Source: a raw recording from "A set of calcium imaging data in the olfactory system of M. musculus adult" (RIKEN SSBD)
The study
The authors use in vivo two-photon GCaMP imaging of olfactory sensory neurons, their axon terminals in glomeruli, and mitral/tufted cells, comparing activity during nasal airflow and during odors at several dilutions. Most recordings are narrow strips scanned at about 28 Hz to follow single sniff cycles.

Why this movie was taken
It is one of many odor trials, not chosen for its content. A living, tracheotomized mouse receives artificial sniffing (one cycle per 0.6 s, inferred) and butyric acid 1:100 (inferred from the file label) for 12 s. Odor onset was not recorded; about 55 s is inferred from sampled trials of this series, so the end would be near 67 s. GCaMP3 reports calcium in mitral/tufted cells, probably dendrites in glomeruli (inferred). Both panels show the same 370 x 24 µm strip, 0.66 µm per pixel, enlarged 3x. Top: fluorescence in gray, fixed contrast. Bottom: blurred dF/F against the mean of 48-53 s; black no change, red +30%, yellow +80%, white +150% or more, blue -25%, cyan -50%. Frames are 0.102 s apart, each the mean of 3 scans, covering 48.0-75.8 s of an 81 s recording. Motion and bleaching are uncorrected; detector offset is not subtracted.

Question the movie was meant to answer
Does fluorescence in this strip change around the odor period or with the sniff cycle, and if so where, when and in which direction?

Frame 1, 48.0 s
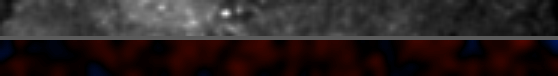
Mitral and tufted cells are the output neurons of the olfactory bulb. Each typically sends a primary dendrite into one glomerulus, where its tuft receives glutamate from sensory axons expressing a single odorant receptor, while local interneurons restrain both the axon terminals and the tufts. Excitation opens calcium-permeable channels in the dendrites, and GCaMP3 reports that calcium with a lag, which blurs fast spiking. Because the tracheotomy separates breathing from nasal airflow, the artificial sniff sets when air reaches the nose. In other work, airflow alone can drive some sensory neurons, so these cells may already follow the sniff before butyric acid adds chemical drive or recruits inhibition.

The strip appears to be at rest, about 7 s before the inferred odor onset. The brighter neuropil, some 65 µm across, is probably a glomerulus packed with labelled dendrites; the compact bright spot at its edge could be a small cell body or a thick dendrite seen end-on. Resting brightness reflects indicator content as well as calcium, so it does not show that this region is more active. Fluorescence sits weakly above baseline in scattered patches that ignore this anatomy. Noise, slight bleaching or sniff phase could explain that, and one frame cannot separate them.

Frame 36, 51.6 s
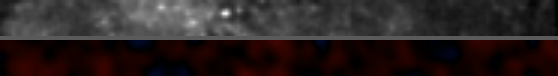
The mitral and tufted cell dendrites are not flat at rest: their calcium already follows the artificial sniff before any odor is expected. Over these six sniffs GCaMP3 rises and falls once per 0.6 s. The swing from trough to peak is about 7% in the neuropil at the opposite end from the compact spot's dim side, about 6% in the neuropil flanking the brighter glomerulus, 4-5% in the dim neuropil beyond the spot, and nearer 3-4% in the brighter glomerulus. The change between single moments looks like shifting patches only because noise of similar size rides on it.

In other work, odorless air entrains sensory neurons, at least partly through their own mechanosensitivity [PMC7378796], although clean air excited under 10% of superficial tufted cells in one artificial-inhalation study [PMC6597857]. Airflow-driven axonal input is therefore the likeliest source here, and unequal drive between glomeruli would explain the territories. Sideways movement locked to the sniff is under 0.1 µm, too small to produce it; a pulsation in depth or traces of odor in the air cannot be excluded. The compact spot and fine processes hold their position, and the average level barely drifts.

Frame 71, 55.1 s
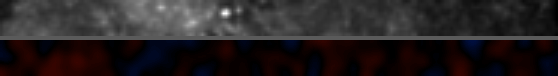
The mitral and tufted cell dendrites keep up the same weak airflow rhythm and show no odor response up to about the inferred onset. Averaged over whole sniffs, no territory moves steadily up or down, and this is a firmer test of rest because the frames after 53 s lie outside the window that defines baseline. The rhythm also continues unchanged: the opposite end and the neuropil flanking the brighter glomerulus swing by about 7% every 0.6 s, the middle neuropil by about 4%, and the dim neuropil farthest from the brighter glomerulus by about 3%. The weak rise of the flanking neuropil at 52.2 s falls near the crest of that rhythm, so it needs neither odor nor lateral inhibition.

The lack of an odor response at 55.1 s does not show that these cells ignore butyric acid. The onset time is uncertain, and odor must still be drawn in, dissolve in mucus, trigger sensory neuron transduction and drive the tufts before GCaMP3 reports it. Because the airflow rhythm already marks each sniff, odor should first show as one crest that outgrows the others.

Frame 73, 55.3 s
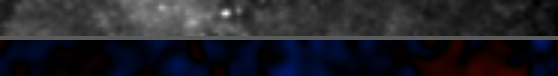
The mitral and tufted cell dendrites are passing into the ordinary trough of the airflow rhythm, and no clear odor response has begun. The middle neuropil slips to about -3% and the brighter glomerulus and the opposite end to about -2%, no deeper than earlier troughs one sniff apart. Such a dip therefore gives no evidence of early inhibition: each breath of air drives a little input, calcium partly clears, and the next inhalation lifts it again.

The dim neuropil farthest from the brighter glomerulus does not join this dip. Its mean sits about 2-3% above baseline while its neighbor falls, a contrast slightly larger than any before it. That could be the first trace of odor-driven calcium in one territory, but it rests on a single frame in dim tissue, where few photons exaggerate relative changes. The compact spot and fine processes hold their position, so a large movement is unlikely.

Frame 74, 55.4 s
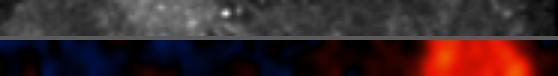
The mitral and tufted cell tufts in one patch of neuropil, far from the brighter glomerulus, have taken up calcium together. Mean GCaMP3 fluorescence there jumps from about 2-3% above baseline to about 30%, and to nearly 40% in its strongest parts, within 0.1 s. That is about ten times the swing airflow alone gave this territory. The active zone is about 70 µm wide, spans the strip's height and has fairly sharp sides, as expected if it is a single glomerulus whose tufts share one receptor's input. The raw fluorescence also brightens there while the compact spot stays put, which argues against movement.

The other territories are still in the trough of the airflow rhythm, near or slightly below baseline, so the drive is selective and comes early in the sniff cycle. The timing fits butyric acid arriving on an early odor sniff. Sensory axons probably release glutamate as a synchronous volley, with excitation among the tufts amplifying it and calcium entering faster than it can be cleared.

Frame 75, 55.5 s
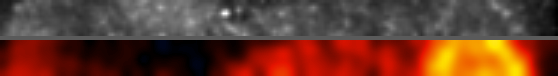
The odor response now involves more than one glomerular territory. In the glomerulus that fired first, the mitral and tufted cell tufts keep accumulating calcium, with GCaMP3 reaching about 50-75% above baseline, highest toward its margins. The dimmer neuropil from the compact spot to this glomerulus, about 115-125 µm wide, goes from near baseline to roughly 15-30% within 0.1 s. A zone at the opposite end of the strip rises to about 17%. The brighter glomerulus between them stays near baseline and the compact spot holds its place, so neither movement nor a shared brightness change explains this.

The later rise, about 0.1 s behind the first glomerulus, could reflect sensory neurons with lower sensitivity to butyric acid, which reach threshold later in the sniff. It begins when the airflow rhythm was due to turn upward in these same territories, so odor seems to build on the input each inhalation already brings. The middle zone rises almost all at once rather than as a front, which favors separate input over spread from the first glomerulus.

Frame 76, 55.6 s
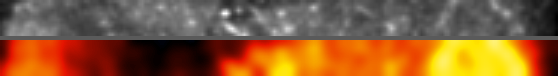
The odor response is strengthening in all the recruited territories. In the first glomerulus, mitral and tufted cell tufts keep gaining calcium, with GCaMP3 reaching about 80-110% above baseline. The middle neuropil climbs from 15-35% to about 40-60%, and to nearly 80% near the compact spot, while the zone at the opposite end rises to about 40-55%, confirming the weak start I noted there. Fine processes beside the spot and along the first glomerulus brighten in place, suggesting that dendrites themselves carry much of the signal.

The late starters are now rising at least as fast as the first glomerulus, so their delay need not mean low sensitivity; receptor kinetics or local inhibition could also set it. The patchy middle zone may hold several glomeruli.

The brighter glomerulus stays near baseline between two active zones, with a sharp edge toward the spot. Its sensory axons probably respond little to butyric acid, though interneuron inhibition could also hold its tufts down.

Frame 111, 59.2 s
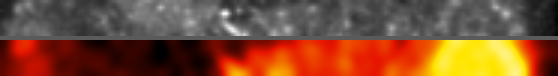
The odor response is a train of calcium pulses, one per artificial sniff, riding on a raised level. Every 0.6 s the mitral and tufted cell tufts receive a fresh volley and then partly clear their calcium. The middle neuropil peaks at 55.7, 56.3 and 56.8 s and so on, at about 66, 97 and 87% above baseline, with troughs of 40-50% between; the opposite end peaks at about 47, 72 and 57%. The second sniff is larger than the first, probably because odor is still filling the nose and calcium is summing.

The two kinds of territory then diverge. By 58.7 s the peaks in the middle neuropil have fallen to about 58% and at the opposite end to about 34%, with troughs near 25% and 8%, while the first glomerulus declines only from about 110% to 95%. Receptor desensitization, presynaptic inhibition of sensory axons or inhibition of the tufts could cause this adaptation; the first glomerulus probably keeps stronger drive, although indicator saturation could hide some decline. The first glomerulus also leads the middle neuropil by about 0.1 s in each cycle.

The brighter glomerulus pulses weakly too, up to 18% early on, and slightly after its neighbors. A pure leak of their light would not lag, so its own tufts may receive weak, late input.

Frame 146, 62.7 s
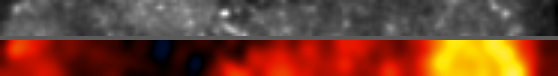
The mitral and tufted cells keep pulsing with every sniff, while the average drive drifts differently in each territory. The first glomerulus weakens slowly: its peaks slip from about 93% to 84% above baseline and its troughs from about 59% to 54%, in core and margin alike. The middle neuropil swings between about 55-60% and 25-30% each cycle and loses only a little. The opposite end recovers from its early decline, with peaks climbing from about 37% to 50% between 59.3 and 61.1 s and holding there. The thick process beside the compact spot peaks at about 80% at 59.9 s and falls to about 70% and below.

A recovery confined to one territory suggests a balance of input and inhibition that resets over seconds, rather than bleaching or a shared loss of odor. The slow decline of the first glomerulus could be receptor desensitization or presynaptic inhibition; bleaching could contribute a little.

The brighter glomerulus averages about 5% above baseline and pulses by a few percent after its neighbors. Small patches that dip between pulses lie around its fine bright points, where a slow sideways drift of about 0.4 µm could produce them, so they are poor evidence of inhibition.

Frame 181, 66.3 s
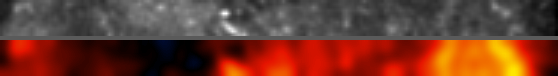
The first glomerulus is losing calcium while odor is probably still present, and the weaker territories hold. Its mitral and tufted cell tufts still answer every sniff, but their peaks fall from about 84% to 71% above baseline and their troughs from about 50% to 43% over these 3.6 s. The drop at 64.4 s is one trough between two pulses: calcium is back near 76% by 64.7 s. Meanwhile the middle neuropil dips to peaks of about 40% at 63.5 s and returns to about 50%, and the opposite end keeps peaks of 35-47%.

The size of each pulse barely changes in any territory; the level beneath it sinks in the first glomerulus. A slowly weakening tonic drive, from receptor desensitization or presynaptic inhibition, would do this without reducing the sniff-by-sniff modulation. Gradual bleaching could add to it, but not explain why the other territories hold.

The thick process by the compact spot strengthens, with peaks climbing from about 47-50% at 62.9-63.6 s to 64-69% at 64.8-66.0 s. It may be a dendrite with its own drive, though a slight focus change remains possible. The brighter glomerulus stays a few percent above baseline and pulses weakly, without lasting dips.

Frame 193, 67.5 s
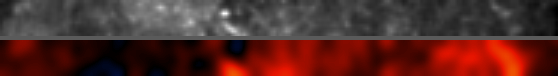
The odor response gives its last two sniff-driven volleys and then fails, near the inferred odor end. GCaMP3 in the middle neuropil rises from about 24% above baseline at 66.3 s to 47% at 66.5 s, falls to 21% at 66.9 s and rises to 49% at 67.1 s. The opposite end does the same, from about 20% to 50%, back to 19% and up to 41%. These continue the once-per-sniff pulses of the whole odor period.

The first glomerulus leads by about 0.1 s in every cycle: it is already climbing at 66.9 s while the others are lowest, which rules out a shared brightness change. Other tufts may wait for a later part of each inhalation, because their receptors need more odor or because inhibition delays them. The thick process peaks with the middle neuropil, at 67.1 s, but fades more slowly, perhaps because a thick dendrite clears calcium more slowly.

From 67.2 s the first glomerulus falls without its expected rise, reaching about 20-40% at 67.5 s, while the middle neuropil and the opposite end fall below every earlier trough, to about 16% and 9%. Odor withdrawal is the likeliest cause.

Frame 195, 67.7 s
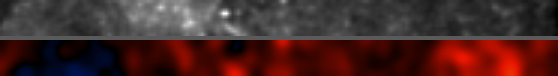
The mitral and tufted cells miss the next sniff-driven volley, so the odor drive has probably ended and the tufts are clearing calcium. After peaks near 66.5 and 67.1 s, the middle neuropil was due to peak again around 67.7 s, but GCaMP3 there sinks from about 16% to 9% above baseline. The first glomerulus declines to about 15-30%, and the thick process from about 30% to 20%. Their remaining signal is probably a mixture of slow indicator decay and residual sensory input.

A small compact structure at the strip's edge, inside the middle neuropil, does the opposite. During odor it was little brighter than its surroundings; now it climbs in raw fluorescence to about 60% above its resting level while the neuropil around it empties. A cell or dendrite that fires when odor leaves would look like this. Such offset responses occur in a small share of juxtaglomerular neurons (3% of responders in one survey [PMC3578271]), and some mitral and tufted cells respond to falling concentration [PMC6397952]. The opposite end is back at baseline. A faint rise of about 15% in a narrow streak of the brighter glomerulus is too weak to call an offset response yet.

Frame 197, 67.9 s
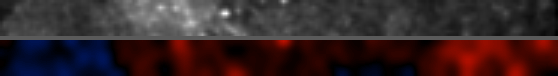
The mitral and tufted cells are clearing their odor-evoked calcium, and the neuropil at the opposite end now slips below its resting level. In the first glomerulus, GCaMP3 falls from about 15-30% to 8-19% above baseline within 0.2 s, with no renewed volley. A fall this quick fits calcium clearance and indicator unbinding with little fresh input. The middle neuropil drops to about 3%, and the thick process to about 11%.

The dip covers most of the opposite-end zone, which odor had excited, and the neuropil flanking the brighter glomerulus, averaging about -4 to -5% and stopping sharply at that glomerulus. Part of it is the coming trough of the airflow rhythm. Interneuron inhibition or an afterhyperpolarization could deepen it, although fading excitation may simply expose earlier bleaching.

The compact structure at the strip's edge keeps rising, to about 75% above rest, while everything around it empties. Its calcium is therefore not leftover odor signal from the surrounding neuropil. The brighter glomerulus sits about 6% above baseline, highest in its narrow streak at about 11-16%, while odor-driven territories fall.

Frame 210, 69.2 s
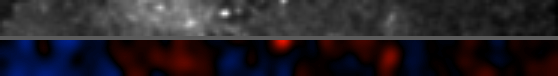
Two small structures respond to the end of the odor while the odor-driven glomeruli fall silent. The compact structure at the strip's edge reaches about 85% above rest in raw fluorescence and holds there. A narrow process near the first glomerulus begins to brighten about half a second later than it, from about 15% to 33%. Neither stood out during odor, when the surrounding neuropil was brighter than now, so this is a delayed offset response rather than retained calcium. A burst after release from inhibition could cause it, as could cells tuned to falling odor. Sideways position hardly changes, and only two spots brighten strongly, so movement is a poor explanation; a stereotyped change in depth is still possible. Offset-excited cells near glomeruli are known [PMC3578271].

The first glomerulus clears its odor-evoked calcium, from about 14% to near 1% over 1.3 s and longest in its core, without another volley; indicator unbinding and residual odor would give such a tail. The brighter glomerulus holds about 6% above baseline, perhaps also relieved of inhibition. The opposite end averages about -5%. Its deepest moment, -8% at 68.1 s, falls in a trough of the airflow rhythm, which is weak over these two sniffs but not absent there.

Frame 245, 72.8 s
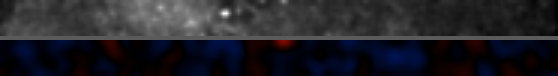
The offset responses fade at different speeds while the airflow rhythm returns. The narrow process near the first glomerulus stays about 30% above rest until 70.0 s, then falls within about half a second. The compact structure at the strip's edge lasts longer, near 90% until 70.5 s and still almost 70% at 72 s. Their different durations argue against a single focus shift, which would fade in both at once. Sustained firing after release from inhibition, or long-lasting dendritic calcium, would fit.

The mitral and tufted cell neuropil is otherwise close to rest and again follows the sniff: the opposite end and the flanking neuropil swing by about 5-6% per 0.6 s cycle, and the middle neuropil by about 4%. Beneath that rhythm the opposite end recovers, from an average of about -5% around 69-70 s to -2% by 72 s. Bleaching should not reverse like this, so slow interneuron inhibition or an afterhyperpolarization that wears off over seconds fits better, although a small focus drift that corrects itself could look the same. The brighter glomerulus loses its weak after-odor elevation, from about 5% to baseline by about 72 s, so a small offset excitation of its tufts remains possible.

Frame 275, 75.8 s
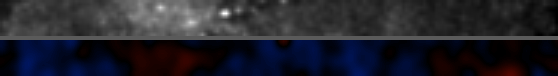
The tissue is back to its resting pattern, a weak airflow rhythm with occasional spontaneous calcium. The opposite end and its flanking neuropil swing by about 6% per sniff, the middle neuropil by about 4%, and the first glomerulus now pulses by about 5-6%, peaking near 73.7, 74.3, 74.9 and 75.5 s. These pulses are somewhat larger than before odor, perhaps because the tufts or their axons recover sensitivity, but they are far below odor volleys.

The brighter glomerulus shows a weak rise at 73.2-73.3 s, averaging about 9% and reaching 15-20% in its streak, then decays over about a second. No airflow pulse in it before odor was this large, and the spot keeps its place, so a spontaneous burst in its tufts fits; a slight depth shift remains possible. Similar small surges occur at unrelated times in other trials of this field, which makes a second odor-off response unlikely.

The opposite end averages only about -1 to -3% over whole sniffs. Its lower value at 75.8 s, about -5%, is one point near a trough of the airflow rhythm, so it does not show that its recovery was lost. The compact edge structure continues to fade but is still about a third above rest.

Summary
Sensory axons carry input into glomeruli, where they excite mitral and tufted cell dendrites and interneurons restrain the exchange. GCaMP3 reports the resulting dendritic calcium with a lag. Before odor these dendrites already followed the artificial sniff, swinging about 3-7% every 0.6 s depending on territory. One probable glomerulus answered odor at 55.4 s, and the middle and opposite-end territories joined by 55.5 s. From then until 67.1 s every sniff brought a calcium pulse on a raised level, largest on the second or third sniff: about 110% above baseline in the first glomerulus, 97% in the middle and 72% at the opposite end. The middle and opposite-end responses weakened within about 3 s and then held or partly recovered; the first glomerulus declined slowly, to peaks near 70%. The brighter glomerulus pulsed only weakly and late. The volley due near 67.6 s failed, and most calcium cleared by 69.2 s. As it cleared, a compact structure and a narrow process brightened, an apparent offset response. The opposite end sat about 5% below baseline for some seconds, then mostly recovered.

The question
The movie answers yes to both parts. Around the odor, fluorescence rises in three territories from 55.4-55.5 s and falls from 67.2 s; the brighter glomerulus rises only about 5% on average. With the sniff, fluorescence rises and falls once per 0.6 s before, during and after odor. During odor the swing is about 28-31% from trough to peak in the three responding territories; without odor it is about 3-7%, strongest at the opposite end and in the neuropil flanking the brighter glomerulus. Three other butyric acid trials of this field show the same rhythm and map. After odor there are small lasting changes in both directions: up in the two offset structures and, weakly, the brighter glomerulus, and down at the opposite end. No airflow record, blank-air trial or recorded odor time is available, motion in depth is unmeasured, and uncorrected detector offset makes the percentages approximate.

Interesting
1. The first glomerulus led the middle neuropil by about 0.1 s in every odor sniff, in all four trials, but showed no such lead with airflow alone. The timing therefore carries odor information. Receptor sensitivity, transduction speed or local inhibition could set it. I am confident of the order, not of the cause; several dilutions aligned to recorded airflow would test it.

2. Two small structures brightened after the odor ended, one by about 85% for several seconds and one by about 30% for about two, again in all four trials and following each trial's own odor end. Known offset-excited juxtaglomerular cells [PMC3578271] or mitral and tufted cells tuned to falling concentration [PMC6397952] could do this, perhaps after release from inhibition. A stereotyped change in depth is the main alternative. Varying odor duration, a calcium-insensitive reference dye and locally blocking GABA receptors would separate these.

3. Airflow alone moved calcium most in the opposite-end and flanking neuropil and least in the first and brighter glomeruli. Mechanosensitive sensory neurons could supply it [PMC7378796], and odor then builds on the same clock. My confidence that it follows the sniff is high, that it is airflow-driven input moderate; stopping the artificial sniff, or imaging the axons, would test it.

